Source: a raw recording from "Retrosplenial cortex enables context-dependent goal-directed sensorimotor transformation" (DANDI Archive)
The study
Thirsty head-fixed mice learn to lick for water within 1 s of a 3 ms single-whisker deflection, but only during one of two background noises, alternating every 20 trials; licking after a 10 ms tone is always rewarded. The authors ask how context changes cortical activity from sensation to movement.

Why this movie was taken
One of many imaging sessions, not chosen for its content. Awake mouse RD039, left dorsal cortex through the cleared skull, widefield; single cells unresolved. GCaMP6f in layer 2/3 excitatory neurons (line inferred): brighter means more population calcium, but blood volume and movement also alter brightness. One dF/F panel, each pixel's 25th percentile subtracted, -2.6% (black) to +4.6% (white); no haemodynamic, motion or bleaching correction. 0-29.85 s, 200 frames, each averaging 15 raw frames (about 0.15 s). Pixels 27.8 µm, enlarged 2x. Anterior right, lateral up, midline bottom; top right corner outside the brain. Pink noise (whisker rewarded). Whisker deflections 2.9, 19.3, 28.3 s; tone 10.9 s; no lick response to any; other movements unlisted. Approximate atlas positions (x from left, y from top, %): whisker S1 (36,42), whisker S2 (34,26), auditory (26,18), tongue/jaw S1 (61,41), tongue/jaw M1 (74,52), anterolateral motor (80,66), whisker M1/M2 (70,81), retrosplenial (43,90).

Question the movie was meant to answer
Does cortical fluorescence change around whisker or tone stimuli or at other times, where, and in what order?

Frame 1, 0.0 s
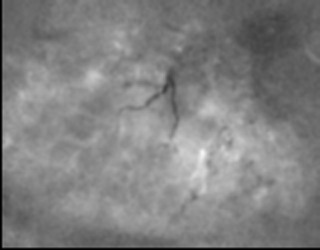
The system is the left dorsal cortex of an awake mouse, where layer 2/3 excitatory neurons carry GCaMP6f and report pooled spiking and input-driven calcium over tenths of a second. Whisker deflection normally reaches whisker S1 through brainstem and thalamus, whisker S2 follows almost at once [PMC6972923], and whisker motor cortex is recruited next. Tones engage auditory cortex, while tongue/jaw and anterolateral motor areas are linked to licking. Here pink noise makes the whisker stimulus worth a lick, so the experiment probes how far each signal travels from sensation toward action. The mouse will not lick to any stimulus in this stretch, so sensory responses may appear without a reward-directed lick.

No stimulus has yet been given. Fluorescence sits about 1-2% above baseline over nearly the whole hemisphere, but the baseline is each site's low quartile, so being above it does not by itself show firing. The pattern is more informative: cortex from tongue/jaw S1 toward medial frontal areas is brighter and anterolateral cortex dimmer, probably ongoing activity tied to arousal or unlisted movement, and whisker S1 does not stand out.

Static vessels should cancel in dF/F, so the dark branching vessel near whisker S1 implies a change in blood volume or a slight brain shift. The bright, narrow medial streak is vessel-like too, and I would not read it as neuronal.

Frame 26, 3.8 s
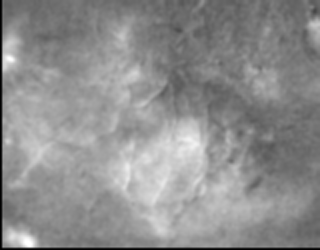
Activity crosses the cortex in two phases, and the first precedes any stimulus. From about 0.6 s a band from tongue/jaw S1 through tongue/jaw M1 toward anterolateral motor cortex brightens to about 3%. Tongue/jaw S1 drops abruptly between 2.4 and 2.6 s and M1 more gradually, still falling after 3 s. Those areas serve the mouth, so unrewarded jaw or tongue movement is plausible.

At the 2.9 s deflection whisker S1 steps up by about 1.5% at 3.0 s, with a smaller rise in whisker S2, as expected for a whisker response. It is not isolated: a stronger focus behind whisker S1, probably parietal or visual cortex, starts to rise no later and saturates at 3.3 s, and limb/trunk S1 climbs from 3.0 s to a first peak at 3.3 s. Whisker motor cortex only creeps upward without a focus. Deflection can suppress mouth cortex in trained mice [PMC8285666], but most of the tongue/jaw S1 fall came earlier. The field outside the brain begins to flicker at 3.2-3.3 s, so body movement probably starts within 0.4 s of the deflection and drives part of this spread.

By 3.8 s the posterior focus has faded and a large patch medial and anterior to whisker S1 dominates, probably limb and trunk S1. The whisker S1 vessel, dark earlier, now has a bright edge, suggesting a calibre change or brain shift.

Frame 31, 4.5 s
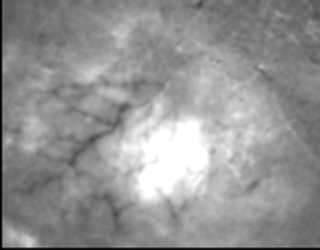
Somatosensory cortex for the limbs and trunk is probably being driven hard by body movement. At 4.1 s a compact focus ignites at the lateral edge of the limb/trunk patch, between whisker and tongue/jaw S1 (possibly forelimb or anterior face cortex), with another near the midline. Both grow by 4.2 s. Activity then strengthens in medial limb/trunk cortex at 4.3 s and fills most of that territory by 4.5 s, while the midline and lateral foci fade. This looks like sequential recruitment of neighbouring body maps, though the saturated display hides the true peak.

This burst comes over 1 s after the deflection, too late for direct whisker input. It builds, however, on limb/trunk activity that has been elevated since 3.0-3.3 s, when signs of movement also began, so a movement provoked by the deflection is possible, and so is a coincidental one.

Tongue/jaw areas recover to about 2%. Medial frontal cortex, including the whisker motor region, rises to about 3.3% at 4.2-4.4 s as a diffuse band along the midline rather than a focus. Blood and brain movement can produce such a band without calcium, so I would not read it as motor cortex firing.

The vessel tree around whisker S1 darkens again from about 4.1 s, roughly 1 s after the rise began, consistent with increased blood volume or brain shift, so dimming there need not mean neuronal suppression.

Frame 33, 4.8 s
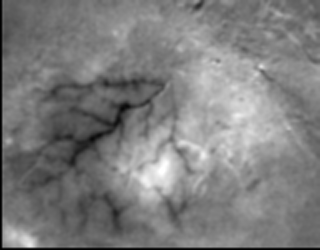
Limb/trunk S1 is dimming from its peak while the movement that drives it probably continues. The anterolateral part of the active territory drops sharply by 4.7 s, while a medial core holds on and has dimmed by 4.8 s. Such a fall within about 0.3 s is plausible for GCaMP6f once firing drops. Foci behind whisker S1 and in lateral cortex also fade. Tongue/jaw cortex keeps a broad elevation, so the whole hemisphere is not simply dimming together. The field outside the brain stays displaced and fine paired edges appear over anterolateral cortex from 4.5 s, so a brain shift is developing and the body has probably not come to rest.

Meanwhile the vessel tree around whisker S1 darkens steadily, and branches become visible over the fading patch. Branches of many orientations darken, mostly without matching bright edges, so dilation with more light-absorbing haemoglobin probably adds to the shift. It started about 1 s after activity rose at 3.0 s, a plausible lag for neurovascular coupling or arousal. It also exaggerates the neuronal decline, and whisker S1's dimming is not evidence of inhibition.

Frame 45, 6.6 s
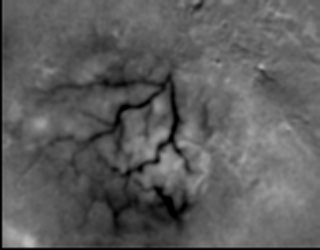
Limb and trunk S1 fires again after a brief lull. The medial patch has dimmed to about 2.5% by 5.1 s, reignites above 4% by 5.4 s and is still strong at 5.7 s, when a strip along the midline and the posteromedial corner also brighten. By 6.0 s activity has shifted anterolaterally, toward probable forelimb cortex beside tongue/jaw S1, and it has largely faded by 6.6 s. This suggests another phase of movement engaging body maps in turn, though no movement record confirms it. The midline signals flicker from frame to frame and may be mostly vascular or brain shift. Tongue/jaw cortex loses its broad elevation, and no stimulus accompanies the bout.

Vessels around whisker S1 are darkest near 5.4-5.7 s, then thin, while branches over and medial to the limb/trunk patch keep darkening through 6.6 s. That delayed shift toward recently active cortex supports neurovascular dilation, so the diffuse posteromedial darkening is probably partly added blood, not just falling calcium.

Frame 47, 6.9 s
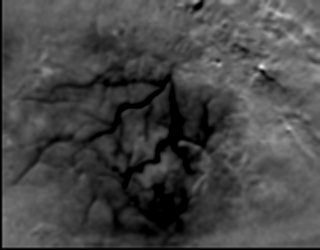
Blood-volume change and brain movement now dominate the signal as the body-map bout dies away, and no stimulus accounts for this. By 6.8 s the residual limb/trunk activity has dropped, the posteromedial focus has vanished and tongue/jaw cortex has dimmed. Between limb/trunk cortex and the midline, reaching the edge of retrosplenial cortex, a dark pool falls below the display floor, then partly recovers on its posterior side by 6.9 s. Falling calcium alone should not outline vessels so sharply.

The vessels around whisker S1 look broader, and by 6.9 s darkening has intensified along the trunk and branches bordering tongue/jaw S1. Delayed dilation after the bout probably contributes, but the abrupt, partly reversible drop seems fast for dilation alone. Paired light and dark edges sharpen over anterolateral cortex at 6.9 s, pointing to a brain shift, perhaps from new body movement. The darkness is therefore not evidence of neuronal inhibition.

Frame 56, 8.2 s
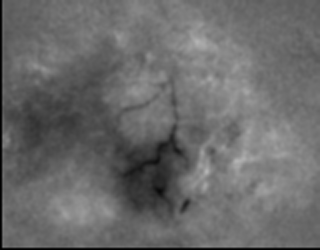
Blood volume probably peaks in the recently active limb/trunk cortex and then clears, with fluctuating calcium superimposed. At 7.05 s, as the brain shift relaxes, whisker S1 recovers by about 2%, more than its neighbours, and a smaller spot brightens in limb/trunk cortex. Part of this is the shift reversing, but the compact whisker S1 patch may be a brief spontaneous whisker movement or contact, since no deflection was given. By 7.2 s the paired edges over anterolateral cortex have gone, yet the vessels stay broad, so shift alone cannot explain them. At 7.4-7.5 s the dark pool swallows the limb/trunk territory, about 1.5-2 s after its last strong activity, a plausible lag for neurovascular dilation. In a GFP mouse of this study, whose label ignores calcium, a similar branching pool falls to the display floor about 2 s after a movement begins, so this abrupt deepening needs no loss of firing.

From 7.8 s vessels thin and the pool shrinks to a medial remnant. Cortex around whisker S1 and toward tongue/jaw S1 brightens, probably as blood clears, perhaps with renewed activity. Posterolateral cortex instead darkens diffusely at 7.8 s without outlining vessels, so a real calcium drop is possible there. A modest posteromedial patch, probably visual cortex, appears by 8.2 s. With no stimulus given, none of this is sensory evoked.

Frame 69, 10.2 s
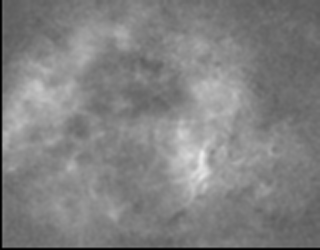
As the blood-volume surge clears, moving patches of calcium activity probably show through again, all without a stimulus. The dark limb/trunk pool pales steadily and the vessel tree around whisker S1 is nearly gone by 9.6 s, about 4 s after the strong body-map activity, consistent with vessels returning to resting calibre.

Cortex behind whisker S1, probably visual areas, rebounds from dark at 8.2 s to a diffuse focus at 8.6-8.9 s, dims, turns dark at 9.6-9.9 s and recovers by 10.2 s. These swings outline no vessels and are faster than the clearing pool, supporting the earlier suggestion of calcium change there. As this focus fades, tongue/jaw S1 brightens by 9.3 s and peaks near 9.6 s, plausibly with unrecorded orofacial movement.

By 10.2 s a patch medial to it strengthens, perhaps forelimb sensorimotor cortex, though its sharp streak looks vascular. A posterolateral band reaching the auditory border also brightens before the tone, so it is not tone evoked; whisker S1 remains quiet.

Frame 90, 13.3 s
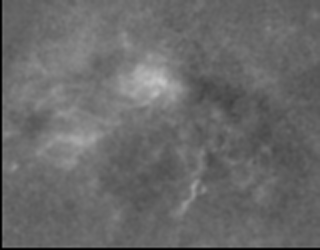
Activity passes from somatosensory cortex into mouth-related sensorimotor cortex, but the tone does not clearly start it. At 10.8 s, just before the tone, foci are already present between whisker and tongue/jaw S1 and behind whisker S1. Auditory cortex does not rise from 10.8 to 11.25 s and then falls. That is weak evidence against hearing: in another mouse of this study that licked to tones, the same approximate site did not rise clearly either.

At 11.55 s, about 0.65 s after the tone, the face focus beside whisker S1 and tongue/jaw S1 ignite together, each to above 3%, with anterolateral motor cortex also up. They sag by 11.7-11.85 s, and at 12.0 s the tongue/jaw S1 to M1 band flares again without the face focus and holds until about 12.6 s, while posterior, probably visual, cortex is dark. At 0.65-1.1 s after the tone, this fits arousal or a jaw or tongue movement without a detected lick better than a direct auditory response; it also resembles the early unrewarded episode.

By 12.9 s the band has collapsed and posterior cortex has recovered. Tongue/jaw cortex remains dim, perhaps partly from added blood. By 13.2 s a compact focus appears anterolateral to whisker S1, perhaps from spontaneous whisker or face movement, since no deflection occurred.

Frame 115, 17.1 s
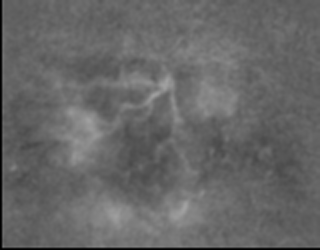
Face-related cortex and the tongue/jaw band fire in many short bouts without any stimulus, sometimes in turn and sometimes together, probably following spontaneous orofacial or whisker movements. The focus anterolateral to whisker S1 fades by 14.0 s, when a separate focus appears in auditory cortex, over 3 s after the tone and so probably spontaneous. At 14.4 s the face focus, the band and posterior, probably visual, cortex are all moderately active; the band flashes at 14.85 s. At 15.3 and 15.6 s the face focus is strong while the band is dim, and at 15.9 s the band is back briefly.

At 16.5 s tongue/jaw and limb/trunk cortex dim. The face focus then ignites at 16.65 s, and at 16.95 s it and tongue/jaw S1 are both above 3%, side by side, while limb/trunk cortex beside them stays dark. Both collapse within one frame, by 17.1 s. Joint firing here means the two territories do not simply exclude each other; a shared movement or arousal drive could recruit both, and separate movements could recruit either alone.

The vessel tree by whisker S1, dark earlier, is now bright, suggesting narrower vessels with less blood. It stays bright while limb/trunk cortex dims, so dilation of those vessels is unlikely and falling calcium probably contributes.

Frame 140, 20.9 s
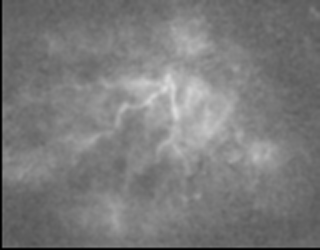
Whisker S1 and S2 answer the 19.3 s deflection, briefly and weakly, while the rest of cortex stays quiet; mouth-related areas activate later. Beforehand activity shifts spontaneously: the face focus and tongue/jaw S1 are active together at 17.6 s, posterior, probably visual, cortex darkens by 17.7 s, the face focus alone saturates at 18.45 s, and posterior cortex is active again by 18.9 s. A sharp streak appears in anterolateral frontal cortex at the brain margin, where movement could cause it. From 18.9 s fluorescence falls over nearly the whole hemisphere, before the deflection, so that quieting is not evoked. Synchronised loss of firing is plausible, but blood could contribute.

At 19.5 s whisker S1 rises by about 1.2% within one frame and a smaller patch in whisker S2 by about 0.8%, while limb/trunk cortex is at its lowest. S1 drops back by 19.65 s; S2 fades more slowly. The S1 spot is the one that brightens after a deflection in another session of this mouse. S2 normally follows S1 by only a few milliseconds [PMC6972923], so their joint appearance is expected. Whisker motor cortex barely changes, and no lick follows.

Tongue/jaw S1 brightens by 20.3 s and spreads medially by 20.9 s, with foci near anterolateral motor cortex and lateral to tongue/jaw S1. This second-long delay suggests orofacial movement without a detected lick, not direct whisker input.

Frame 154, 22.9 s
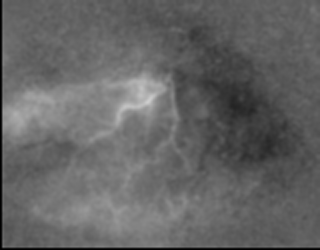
Mouth-related cortex keeps firing in short bouts and falls silent between them together with lateral frontal cortex, probably as spontaneous orofacial movement starts and stops. The broad tongue/jaw S1 activity condenses into a focus at 21.0 s, forms two bright adjoining foci by 21.6 s, collapses by 22.0 s, and flares again at 22.2 and 22.65 s. The focus near anterolateral motor cortex instead fades by 21.9 s, so the two areas are not locked together. No stimulus falls in this interval.

Posteromedial cortex, probably medial visual and retrosplenial, activates at 21.9 s, dims, then returns as a broader band along the midline by 22.6 s.

A dark arc across lateral frontal cortex and tongue/jaw M1 first appears at 22.05 s, lifts at 22.2 s, returns more deeply at 22.35-22.5 s, lifts at 22.65 s and is back at 22.9 s. The arc outlines no vessels and swings by more than 1% between successive frames, much too fast for blood to enter and leave, so repeated calcium falls are the better reading. The face focus at the anterior edge of whisker S1 is active from 22.5 to 22.9 s, both when the arc is dark and when it lifts. Whisker S1's brightening comes over 3 s after the deflection, too late to be directly evoked.

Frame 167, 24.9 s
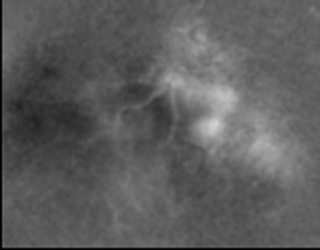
Activity hands over from whisker-adjacent to mouth-related cortex with no stimulus, probably as the mouse makes successive spontaneous face movements. Posterior, probably visual, and near-midline cortex are active at 23.3 s, then fade as weak, transient foci appear at tongue/jaw S1 and medial to it by 23.6 s. The focus anterolateral to whisker S1 rebuilds at 24.0 s and is strongest, near saturation, at 24.15-24.3 s, while the arc over lateral frontal cortex and tongue/jaw M1 is dark.

At 24.45 s the face focus is fading while the tongue/jaw band and posterior cortex are already on, so the two overlap for a frame. By 24.6 s the pattern has reversed: tongue/jaw S1 forms two foci, a band runs through M1 toward anterolateral motor cortex, and a small focus flashes in medial trunk or parietal cortex. The band sags at 24.75 s and is back at 24.9 s as posterior cortex darkens, which looks like two pulses rather than one sustained burst. Propagation between the areas or separate movements could explain the order.

The arc reverses by nearly 2% within one 0.15 s frame, while the whisker S1 vessels stay bright, which strengthens the earlier reading of a calcium drop rather than added blood.

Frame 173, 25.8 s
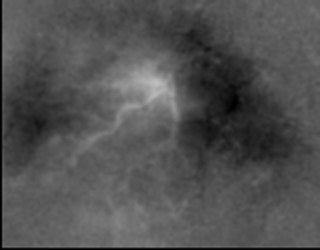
Mouth-related cortex shuts down and face cortex beside whisker S1 then fires, reversing the handover seen at 24.6 s, again without a stimulus. The tongue/jaw S1 to M1 band starts fading at 25.1 s and has largely collapsed by 25.2 s; its medial focus lasts until 25.4 s. A weak patch at the medial edge of whisker S1 is clearest at 25.5 s, then the focus anterolateral to whisker S1 ignites by 25.6 s. By 25.8 s it has weakened, leaving activity nearer whisker S1 and S2. Handover in both directions argues against fixed one-way propagation and fits alternating face movements, though none is recorded.

Tongue/jaw and lateral frontal cortex turn darker as the focus ignites, and deepen by 25.8 s. This repeated pairing could reflect inhibition or withdrawn shared drive. The abrupt onset favours falling calcium, but fine dark vessels there from 25.2 s, and a plausible lag after the bout, mean added blood probably contributes.

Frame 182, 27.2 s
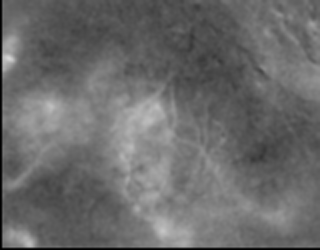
Activity moves away from face cortex into trunk and visual areas, then limb/trunk S1 switches on with probable body movement, all before the 28.3 s deflection. As the focus beside whisker S1 fades, a compact focus ignites by 26.1 s in medial trunk or parietal cortex, growing at 26.3 s and fading by 26.4 s. Posterolateral cortex, probably lateral visual and bordering auditory cortex, builds to a broad peak at 26.7 s and largely collapses by 27.0 s.

By 27.2 s a band joins the medial edge of whisker S1, limb/trunk cortex and the midline, recalling the 4.5 s bout. Paired edges at the anterolateral brain margin indicate simultaneous brain shift, so its sharp borders and the bright marginal spots are not purely neuronal. A weak medial frontal patch lies anterior to whisker motor cortex.

The dark frontal arc pales over about a second, slower than its reversal at 24.6 s, supporting a contribution from added blood. The bright whisker S1 vessels also dim, suggesting refilling or displacement.

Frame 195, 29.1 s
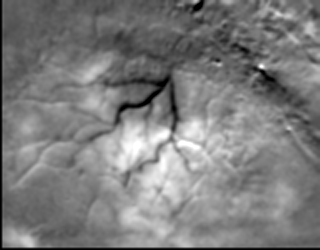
Limb/trunk S1 sustains another bout of firing, probably during body movement, and the 28.3 s deflection adds no clear response. By 27.4 s the band has condensed into a compact patch, brightest toward probable forelimb cortex. At 28.05 s much of the hemisphere brightens at once, at least 0.1 s before the deflection, suggesting an arousal- or movement-linked surge. Limb/trunk S1 climbs further at 28.2 s. Weak foci near whisker S1 and S2 belong to this surge and also precede the stimulus.

From 28.35 s cortex dims. Whisker S1 falls too, but at 28.5 s it loses less than its neighbours, at about the spot that answered the 19.3 s deflection. A small response buried in the decline is possible but not established, and whisker motor cortex shows no focus. Limb/trunk S1 flares again at 28.95-29.1 s, with a focus at S2, too late for direct whisker input; the sharp streak beside the medial vessel fork is probably brain shift.

The whisker S1 vessels start darkening at 27.4 s, perhaps too early for coupling to this bout alone; a bright edge at 27.8 s implicates brain shift, which persists anterolaterally. By 28.8 s wide dark branches replace most of that edge, favouring dilation, probably from arousal and activity. This added blood could mask a small whisker response.

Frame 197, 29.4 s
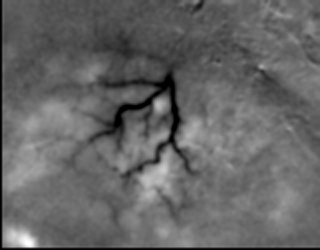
The limb/trunk S1 burst is dying down while brain displacement briefly relaxes and vessels fill around it. By 29.3 s the paired edges have largely gone and the sharp streak beside the medial vessel fork has faded. Genuine activity probably remains in a medial limb/trunk core that is still visible at 29.4 s, though it has dropped from about 3.5% to 2.4%, and the S2 focus is weakening.

A compact focus appears by 29.3 s between whisker and tongue/jaw S1, perhaps forelimb or face cortex, about 1 s after the deflection and so too late for direct input. Posterior, probably visual, cortex also brightens diffusely. The far posteromedial corner stays bright, but at the edge of the view this may be vascular.

The vessel tree darkens and broadens on all branches without bright edges, which favours dilation about 2 s after the 27.2-27.4 s activity. The added blood exaggerates the neuronal decline.

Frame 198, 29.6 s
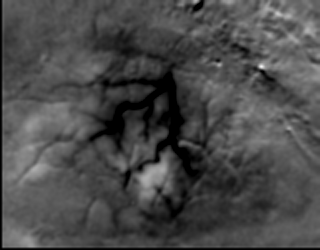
Limb/trunk S1 is fading, with a medial core that only outlasts its surroundings, while a renewed brain shift and added blood darken much of the cortex around it. The core's signal halves, from about 2.4% to 1.2%, in one frame; it still stands out because neighbouring cortex drops further. Some firing may persist there, but shift and blood prevent separating it from a calcium decline. The focus between whisker and tongue/jaw S1 is lost beside the broadening vessels, and the S2 focus weakens; neither loss shows that firing stopped.

Paired light and dark edges return over anterolateral cortex and beside the medial vessel fork, so further body movement is plausible but unrecorded. Every branch around whisker S1 widens within about 0.15 s, too abrupt for dilation alone, which probably adds to the shift.

Medial frontal cortex, including whisker motor cortex, darkens with fine vessels outlined, much like the pool at 6.8 s, so this is not evidence of inhibition. The far posteromedial corner fades just as abruptly, supporting a vascular or movement origin.

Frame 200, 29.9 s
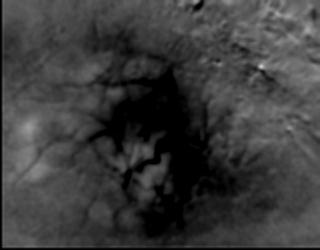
Limb/trunk S1 is probably losing its firing while blood floods its neighbourhood, repeating the sequence that ended the bout at 7.4 s. The medial core keeps dimming at 29.7 s and 29.9 s. Darkness meanwhile spreads from the vessel branches into the tissue between them, swallowing the anterior part of limb/trunk cortex, the edge of whisker S1 and cortex toward the midline. Probable forelimb cortex, active from 27.3 s and strongest near 28.1 s, lies within this pool, so a lag of roughly 1.5-2.5 s again fits neurovascular dilation, probably in smaller vessels too. A GFP mouse of this study develops a similar pool without any calcium signal, so falling calcium may add to the sudden deepening but is not required, and the display floor prevents separating them.

The bright edge beside the medial vessel fork disappears while the darkness persists, so brain shift alone cannot explain it. Posterior, probably visual, cortex keeps a small patch near 1% that has been there since about 29 s, so the hemisphere is not dimming uniformly. It is probably spontaneous or movement-related, and whisker S1 is now unreadable.

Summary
Layer 2/3 excitatory neurons report pooled calcium through GCaMP6f while blood volume and brain movement modulate the same light. The cortex was active throughout, mostly without a stimulus. A tongue/jaw S1-M1 band was bright from 0.6 to about 2.4 s and returned at 11.6-12.6, 14.9, 15.9 and 24.5-25.1 s; tongue/jaw S1 bouts occurred at 16.95 and 20.3-22.7 s. A face-related focus beside whisker S1 peaked at 15.3-15.6, 18.45, 24.15 and 25.65 s with the band dim or unchanged, but fired together with tongue/jaw S1 at 11.55, 16.95 and 17.55 s. Posterior, probably visual, cortex fluctuated as well. Limb/trunk S1 rose from 3.0 s, fired strongly to about 6.2 s and again at 27.2-29.4 s, probably with body movement; signs of movement began 0.3-0.4 s after the first deflection. Each episode was followed by broadening vessels and a dark pool, at 6.8-7.5 s and 29.6-29.9 s, probably added blood combined with brain shift. In a GFP mouse of this study a similar pool forms without calcium signal, so falling calcium is not required. After the first episode, vessels largely recovered by 9.6 s and were brighter than baseline by 17.1 s.

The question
Yes for one whisker stimulus, only partly for the others. After the 19.3 s deflection, whisker S1 rises about 1.2% and whisker S2 about 0.8% at 19.5 s against a quiet hemisphere, at the S1 site that responds in another session of this mouse. S1 has dropped back a frame later, and whisker motor cortex barely changes. At 2.9 s whisker S1 steps up about 1.5% by 3.0 s, but a stronger posterior focus rises no later and limb/trunk activity and movement follow, so the evoked part cannot be isolated. At 28.3 s a surge that began at 28.05 s, vessels and shift hide all but a faint relative sparing of whisker S1. After the 10.9 s tone, auditory cortex does not rise; face and mouth areas ignite 0.65 s later, too late for a direct response. S1 and S2 cannot be ordered at 0.15 s, since S2 lags by only about 3 ms [PMC6972923]. Most fluorescence changes are not stimulus-locked.

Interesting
1. The 19.3 s deflection reached whisker S1 and S2 but produced neither a clear frontal response nor a lick. The signal may have stopped short of motor cortex in this unengaged moment, or the frontal part may be too small to see in one trial. The sensory response is fairly secure, its failure to spread is not. Averaging missed and licked trials with matched prior activity would test it.

2. The face focus and the tongue/jaw band sometimes trade places (24.15-24.6 s; 25.2-25.65 s) and sometimes fire together (11.55, 16.95 s). Raw traces are not anticorrelated; a modest negative relation with medial tongue/jaw S1 and M1 appears only after removing the shared signal, which can itself create one. Separate movements explain this as well as inhibition does. Face video, then silencing one area, would test it.

3. Limb/trunk activity precedes the dark pool by about 1.5-3 s, and vessels begin darkening within about 1 s; elsewhere blood volume lags GCaMP by 0.6-0.8 s on average [PMC7556878]. The anterolateral paired edges match throughout both episodes, so the brain probably shifts to a similar position each time. I am fairly sure that blood and shift both contribute, less of their shares. Reflectance imaging with image registration and body video would separate them.

